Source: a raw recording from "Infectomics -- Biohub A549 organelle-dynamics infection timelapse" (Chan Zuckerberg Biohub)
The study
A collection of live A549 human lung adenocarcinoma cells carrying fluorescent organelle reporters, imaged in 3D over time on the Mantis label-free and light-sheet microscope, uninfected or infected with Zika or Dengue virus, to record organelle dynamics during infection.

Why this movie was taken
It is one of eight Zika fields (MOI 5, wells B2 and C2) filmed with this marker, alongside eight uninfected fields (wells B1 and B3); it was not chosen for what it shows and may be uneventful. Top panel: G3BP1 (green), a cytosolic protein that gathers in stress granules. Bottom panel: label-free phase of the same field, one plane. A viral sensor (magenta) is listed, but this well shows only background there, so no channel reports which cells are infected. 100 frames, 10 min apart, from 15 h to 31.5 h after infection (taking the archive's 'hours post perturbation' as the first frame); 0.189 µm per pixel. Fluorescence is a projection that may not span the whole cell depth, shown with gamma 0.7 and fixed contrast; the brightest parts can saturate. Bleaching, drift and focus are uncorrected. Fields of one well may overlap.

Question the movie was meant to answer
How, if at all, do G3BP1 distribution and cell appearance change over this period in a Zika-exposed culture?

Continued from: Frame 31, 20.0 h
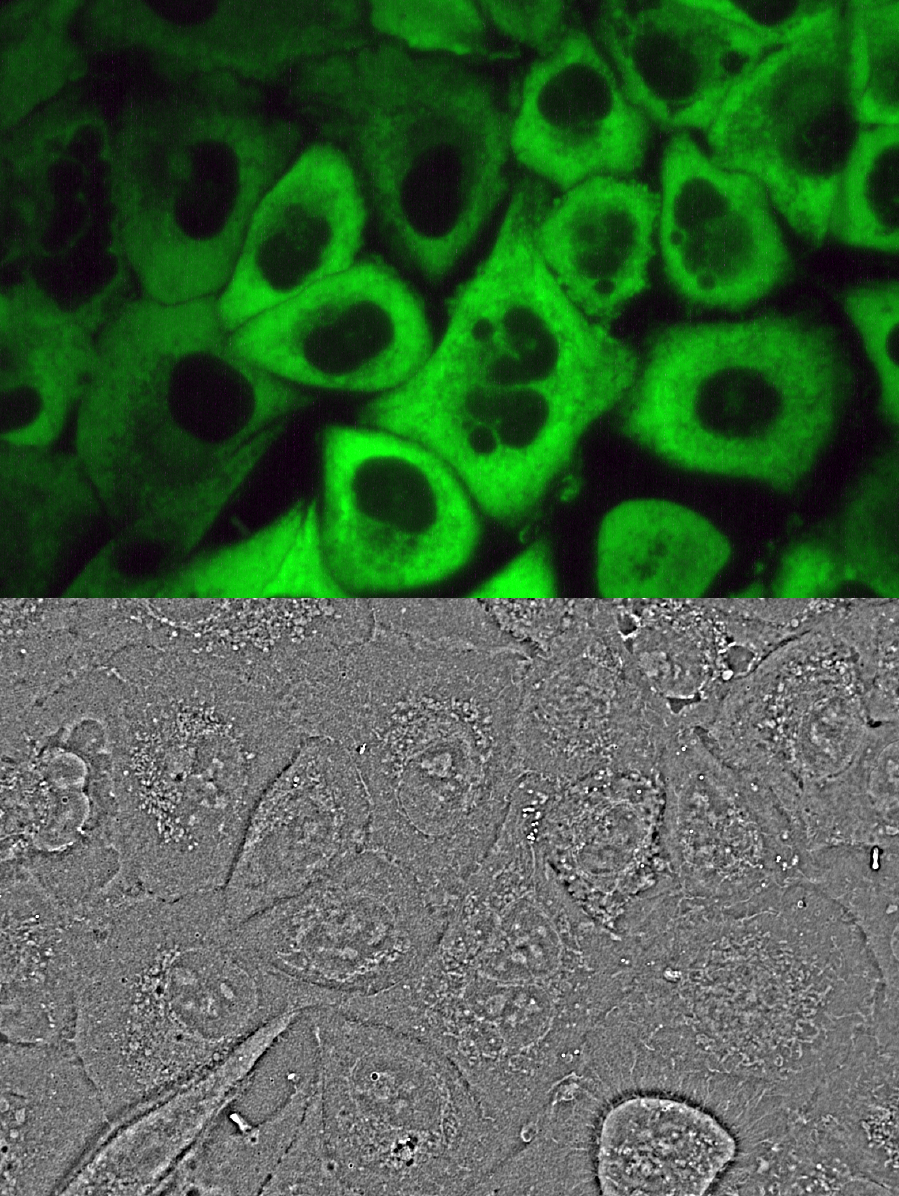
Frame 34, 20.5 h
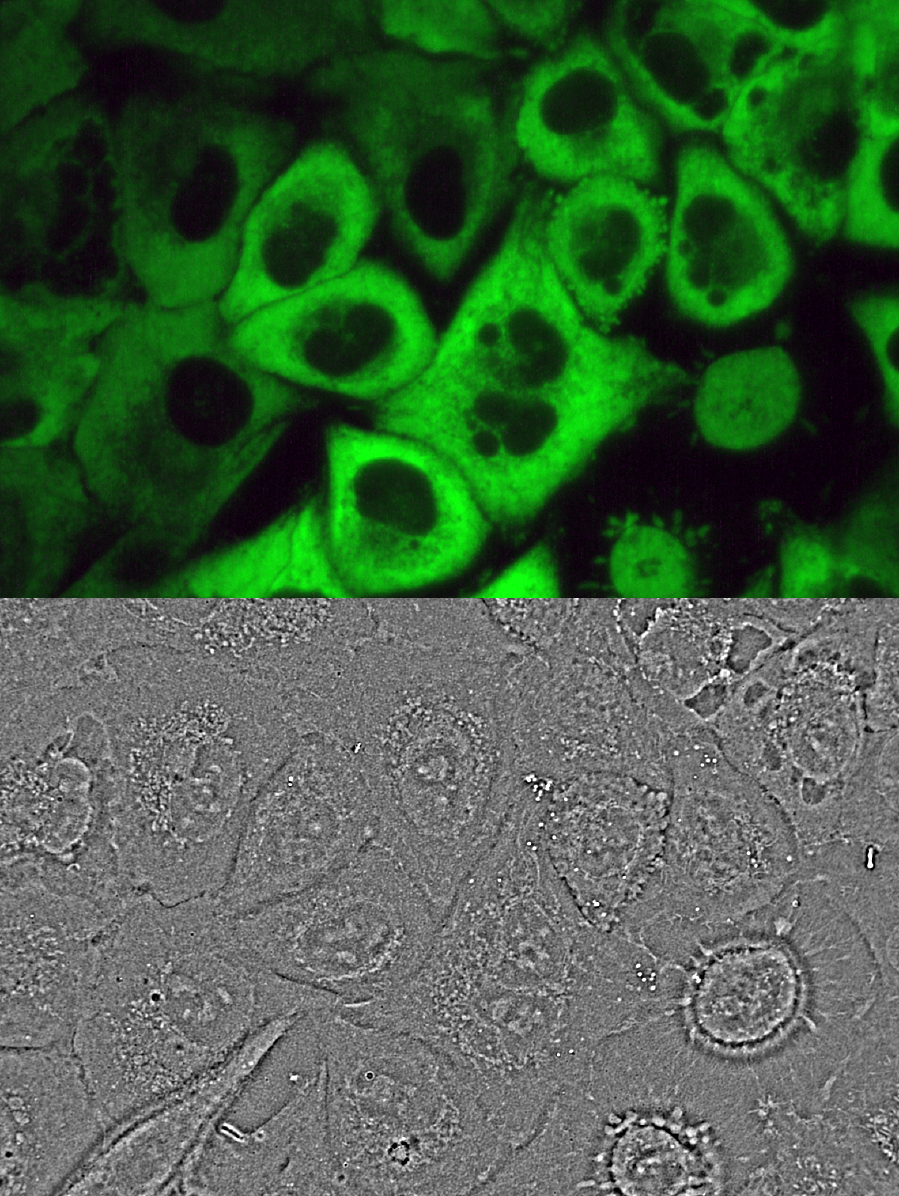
The large oval cell enters mitosis only minutes after its neighbour below. Its nucleus still excludes G3BP1 at 20.0 h; by 20.2 h G3BP1 fills that space while the cell is still angular, and by 20.3 h it is round on retraction fibres. Envelope breakdown thus again precedes full rounding, probably driven by CDK1. The binucleate cell pushes a process into the vacated space, then its tip thins.

The lower mitotic cell shows an irregular, elongated G3BP1-poor zone at 20.2 h, probably chromosomes, and by 20.5 h is smaller and heavily blebbed. Anaphase or cytokinesis is likely, but death is not excluded.

In two upper-right cells, G3BP1-free, smooth-edged cavities open next to the nucleus at 20.0 h and multiply by 20.5 h, matching smooth compartments in phase, so they are vacuoles. The first to show them is a daughter of the 18.3 h division, so cells can start to vacuolate within two hours of dividing. They resemble the cavities that the left-edge cell has carried since 15.2 h. Zika causes ER-derived vacuolation in other cells (PMC6971992), but macropinosomes or swollen endosomes also fit. Clear granules have not returned.

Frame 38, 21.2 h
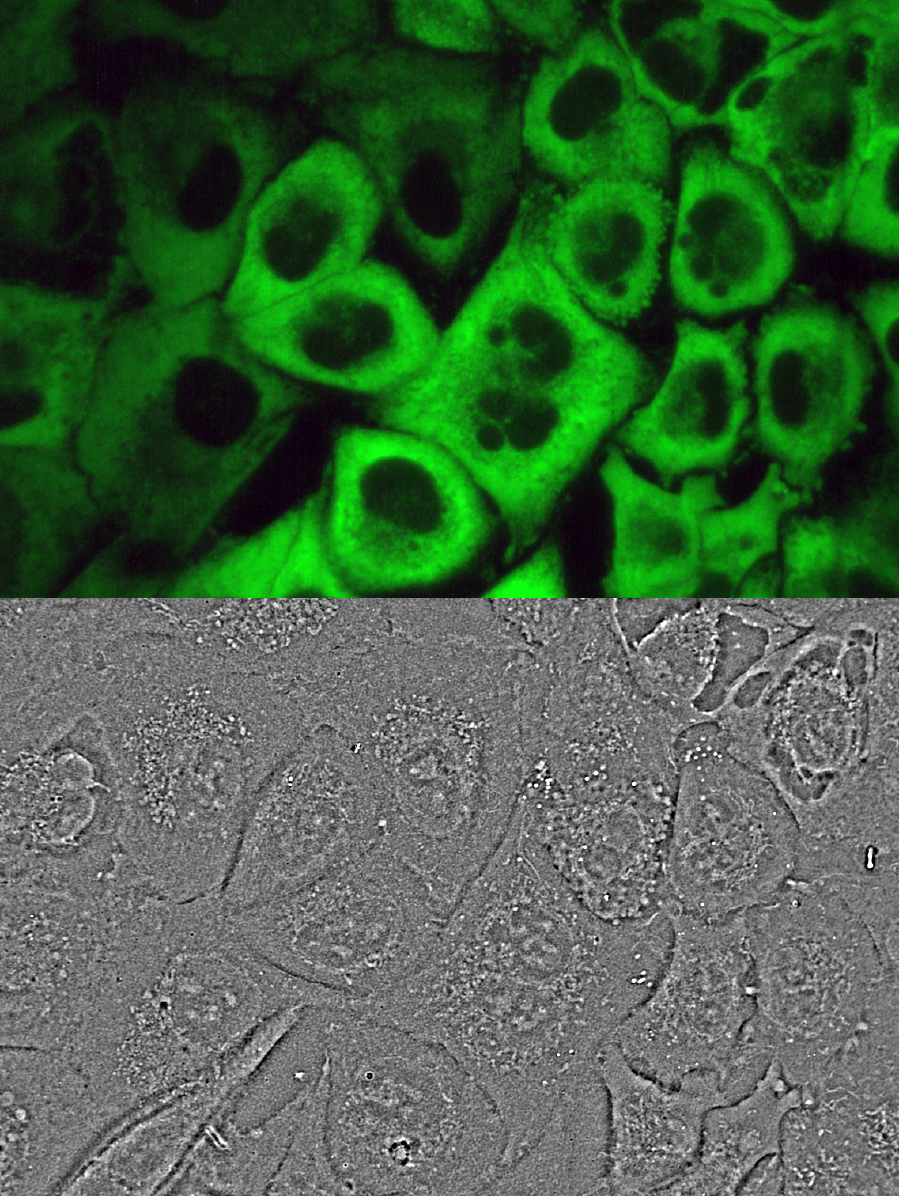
The large oval cell completes mitosis normally. About half an hour after envelope breakdown, by 20.7 h, it is elongated and furrowed, with two separated G3BP1-poor bars that are probably segregated chromosomes. Such quick progress suggests prompt satisfaction of the spindle checkpoint. Blebs crowd its poles, probably releasing cortical pressure as the actomyosin ring constricts. By 20.8 h the daughters are separate and ragged, with compact G3BP1-free nuclei; envelopes have probably re-formed. By 21.2 h both are flatter and smoother, and the binucleate cell's process has withdrawn.

The lower cell blebs most violently at 20.7 h, then flattens into two adjoining bodies, so death is now unlikely; its sister was probably hidden or partly outside the field.

In the upper-right cells, the vacuole-like cavities become fewer and larger, wrapping around the nuclei, suggesting swelling and fusion. These cells retain G3BP1, arguing against membrane rupture. No stress granules reappear, and infection remains unproven.

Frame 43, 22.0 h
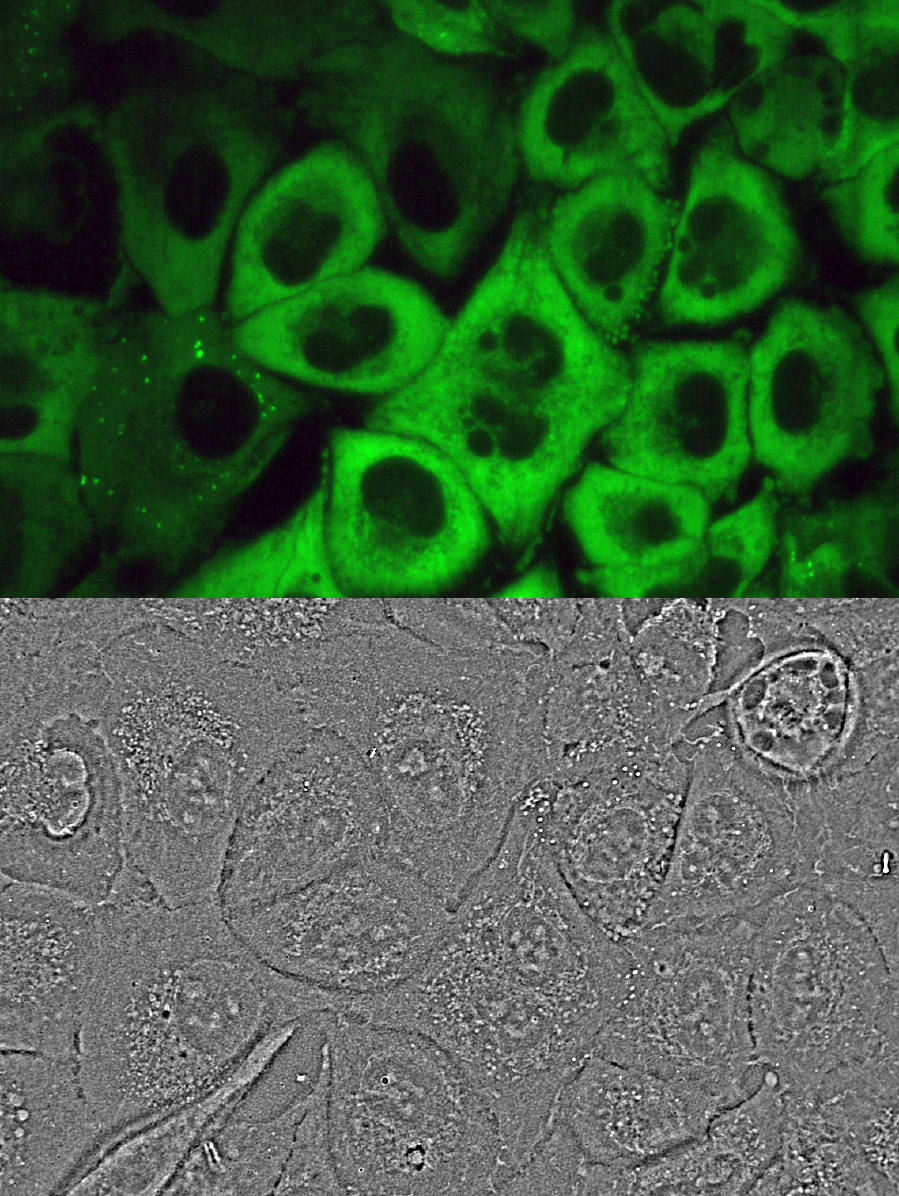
A second wave of G3BP1 condensation has begun. In the weakly expressing cell left of the sheet's centre, the cytosol is smooth at 21.7 h, carries many fine puncta by 21.8 h and has brighter, larger ones by 22.0 h, while the diffuse signal between them looks weaker. This fits stress granules nucleating on mRNA released from stalled ribosomes, then growing by recruiting G3BP1 and probably fusing. A cell at the lower right gains clustered granules at the same time, and fainter puncta appear near the upper left. Near-synchronous onset in separated cells could reflect a shared stress as well as PKR sensing viral RNA; most bright cells remain diffuse.

The vacuolated upper-right cell is probably entering mitosis. G3BP1 fills its former nuclear space by 21.7 h, and by 22.0 h it is round on short retraction fibres, with vacuoles pushed to its rim. Rounding before death remains possible.

The recent daughters flatten and close the gaps around them, consistent with normal re-entry into interphase.

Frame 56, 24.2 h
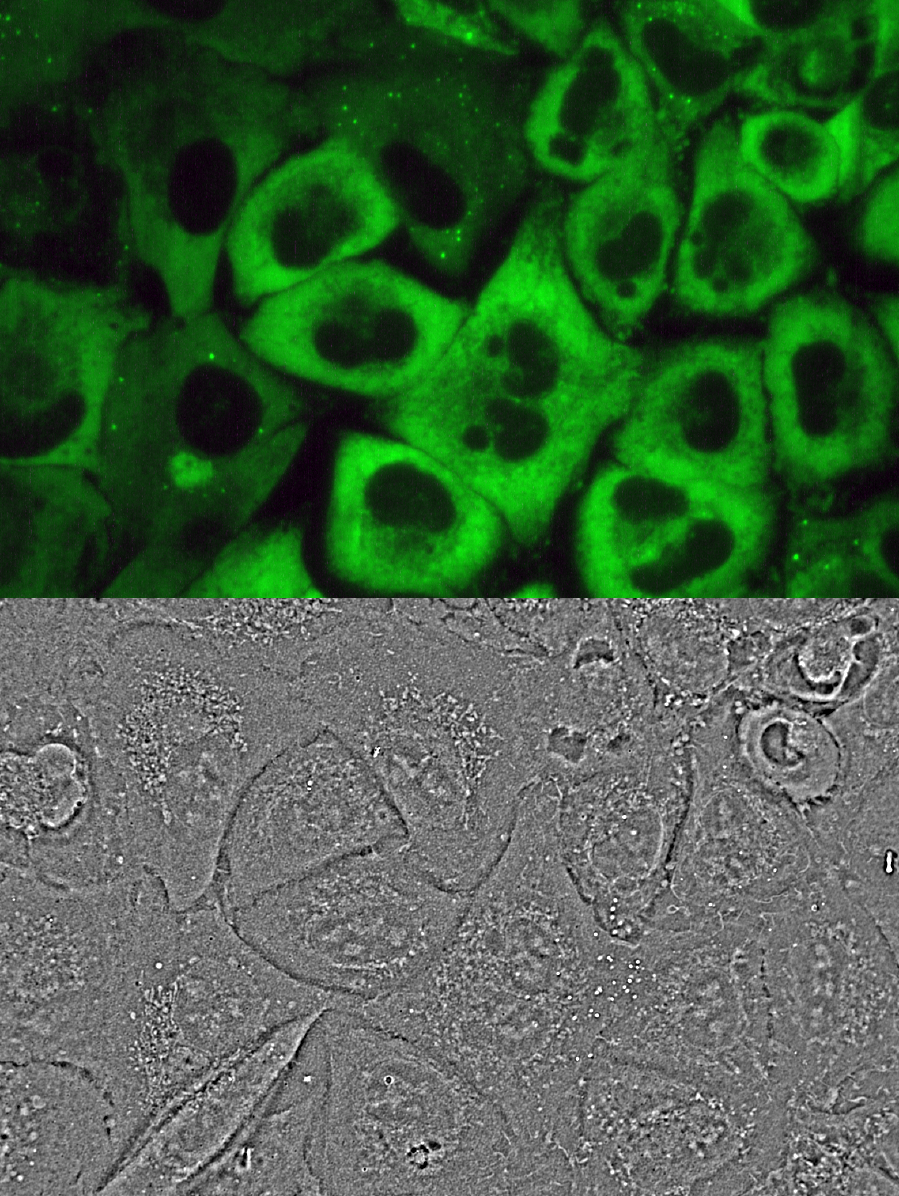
Vacuoles and G3BP1 granules now change together. In the upper-right daughter of the 18.3 h division, puncta fill the cytoplasm at 22.3 h as its large vacuoles lose their outlines, which are gone by 22.5–22.7 h; cavities re-form by 24.2 h. The left-edge cell, whose cavities have merged into one moat around the nucleus, likewise gains puncta from 23.7 h as the moat's edge fades. Emptied vacuoles would dilute the cytosol, so osmotic stress could be one trigger; shared viral stress could drive both.

The left-of-centre cell keeps fewer puncta, and from 22.8 h fine grains gather beside its nucleus into a compact G3BP1 patch about 7–8 µm across, possibly a viral replication site or an aggregate. By 24.2 h, puncta fill another weakly expressing cell above.

Two sister cells at the lower right have rejoined, giving a second binucleate cell: a border remains at 22.3 h, but by 22.7 h G3BP1 is continuous around both nuclei. They are probably the daughters of the lower mitotic cell, so the furrow regressed.

The vacuolated upper-right cell was indeed in mitosis: it splits by 22.7 h, and a nucleus excludes G3BP1 in its lower daughter by 23.5 h. Most cavities stay with the upper daughter.

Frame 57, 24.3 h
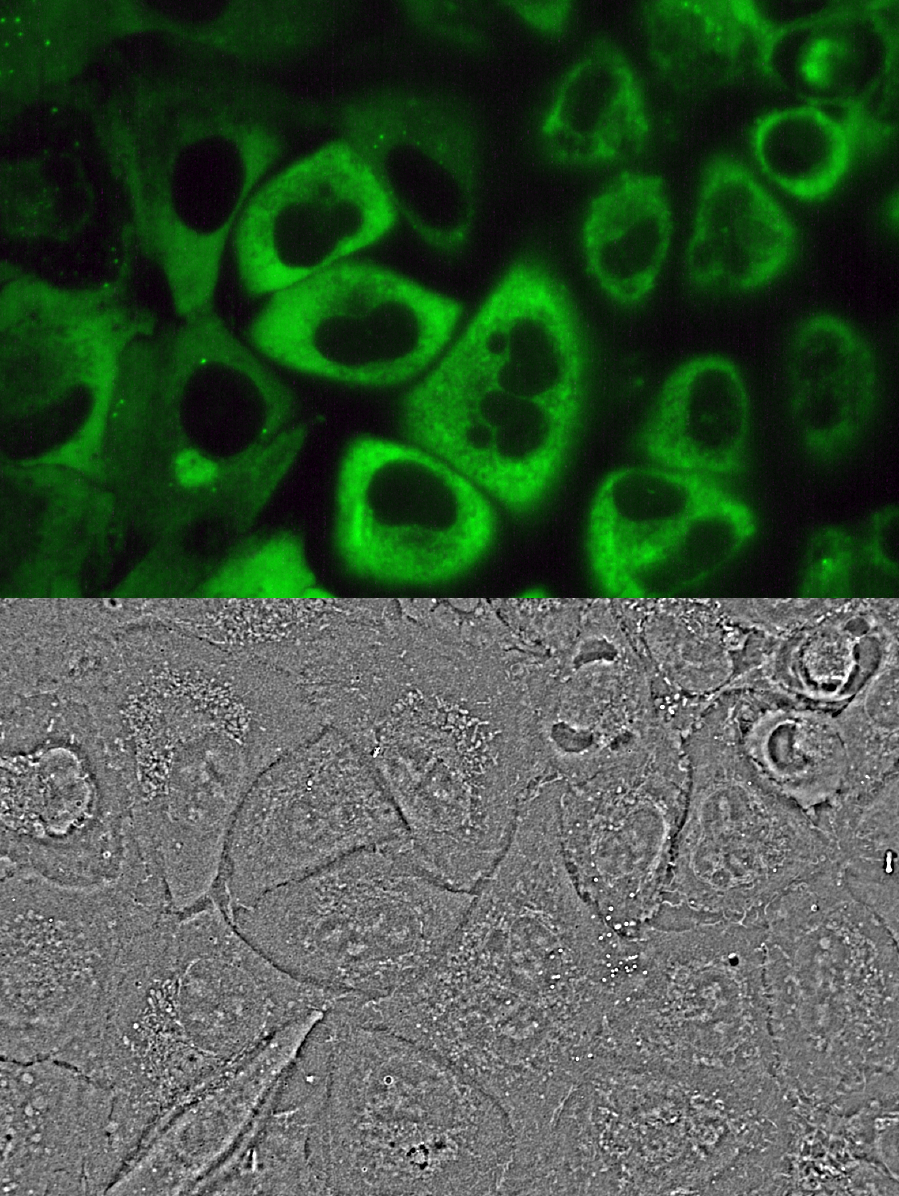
The cells on the right have not shrunk or lost G3BP1. Phase shows their borders and contacts where they were at 24.2 h, so the imaged fluorescence layer has probably shifted upward there, leaving out their thin margins and sampling only the thicker cytoplasm around each nucleus. A real contraction or G3BP1 leakage should have opened gaps or disrupted the cells in phase.

For the same reason, the fewer puncta in the weakly expressing upper-middle cell cannot be read as granule disassembly: much of its flat cytoplasm has dropped out too, though a few puncta remain. The left-of-centre cell, less affected, keeps its compact juxtanuclear G3BP1 patch and a few puncta, so that local accumulation is stable.

Both binucleate cells still show continuous G3BP1 around paired nuclei in this probably higher layer, which argues against mere overlap of thin edges. In phase, vacuole-like crescents still flank the upper daughter's nucleus, so its vacuolation persists.

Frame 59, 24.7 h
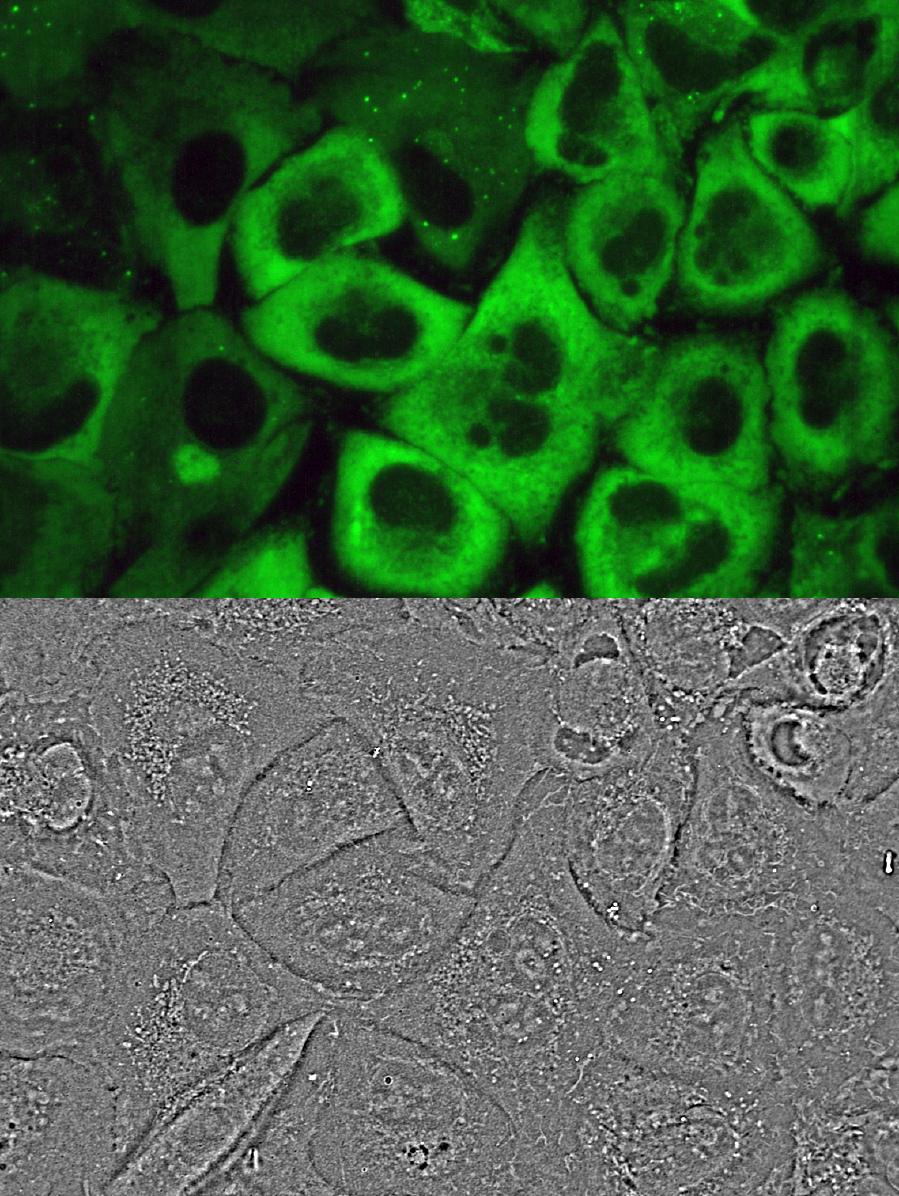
The cells on the right never lost G3BP1 or retracted: their broad margins return within 20 min while phase contacts hold steady, so the imaged layer has probably moved back toward the substrate. That strengthens the optical explanation given at 24.3 h. The paler nuclei there probably reflect cytoplasm beneath them entering the layer, not G3BP1 import.

G3BP1 granules are still present in the weakly expressing upper-middle cell, where many small puncta reappear by 24.5 h in the flat cytoplasm around the nucleus and remain at 24.7 h. They lay mostly outside the earlier layer, so translation probably remains partly stalled in this cell. Puncta also persist in the upper-left cells, and a few mark a lower-right one, while the brightest cells stay diffuse. The left-of-centre cell keeps its juxtanuclear patch but few puncta, suggesting that the patch is not an ordinary transient granule.

Both binucleate cells persist, and the vacuolated upper daughter retains its cavities without visible rupture. Infection remains unproven.

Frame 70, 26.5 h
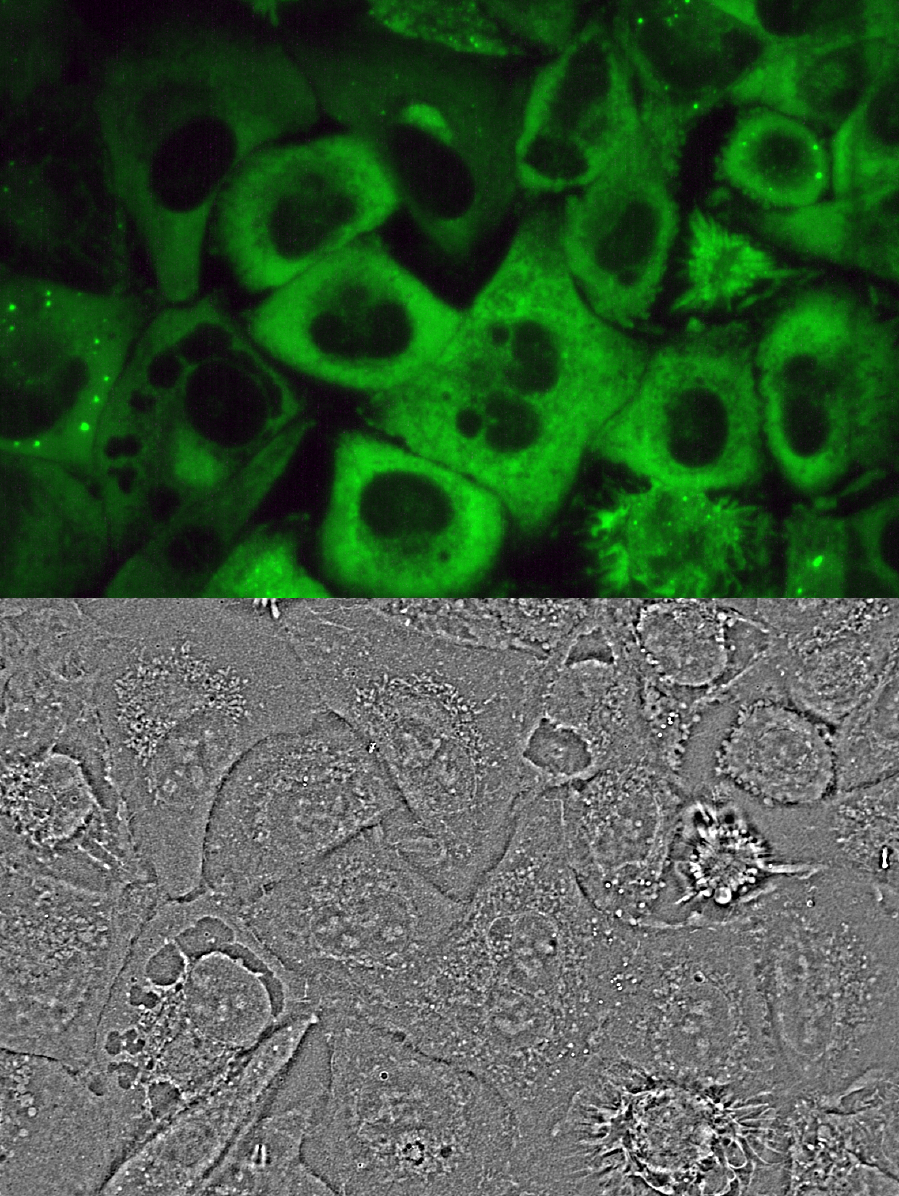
The culture now shows clear cytopathic change. The triangular upper-right cell, a daughter of the division seen at 15.2 h, is still spread at 26.0 h, is a contracted, lobulated body by 26.2 h and is smaller still on retraction fibres by 26.5 h. Apoptosis is likelier than mitosis because it keeps shrinking; its sister stays spread. The second binucleate cell follows a longer course: G3BP1-free cavities open around its nuclei from 24.8 h, puncta join them by 25.3 h, and by 26.5 h it contracts into a spiky mass without clear nuclei, probably dying. Granules are therefore not confined to weak expressers, but the triangular cell showed no clear ones beforehand, so they are not a required step.

The left-of-centre cell, intact at 25.8 h, has many G3BP1-free vacuoles around its nucleus by 26.2 h, bounded by sharp rims in phase and perhaps swollen ER, as reported in Zika infection (PMC6971992). Its juxtanuclear patch persists, and the upper-middle cell builds a similar one from about 25 h as its puncta fade. This repeated sequence makes chance overlap unlikely and fits G3BP1 relocating, perhaps to viral replication membranes. New puncta at the left edge show condensation still spreading.

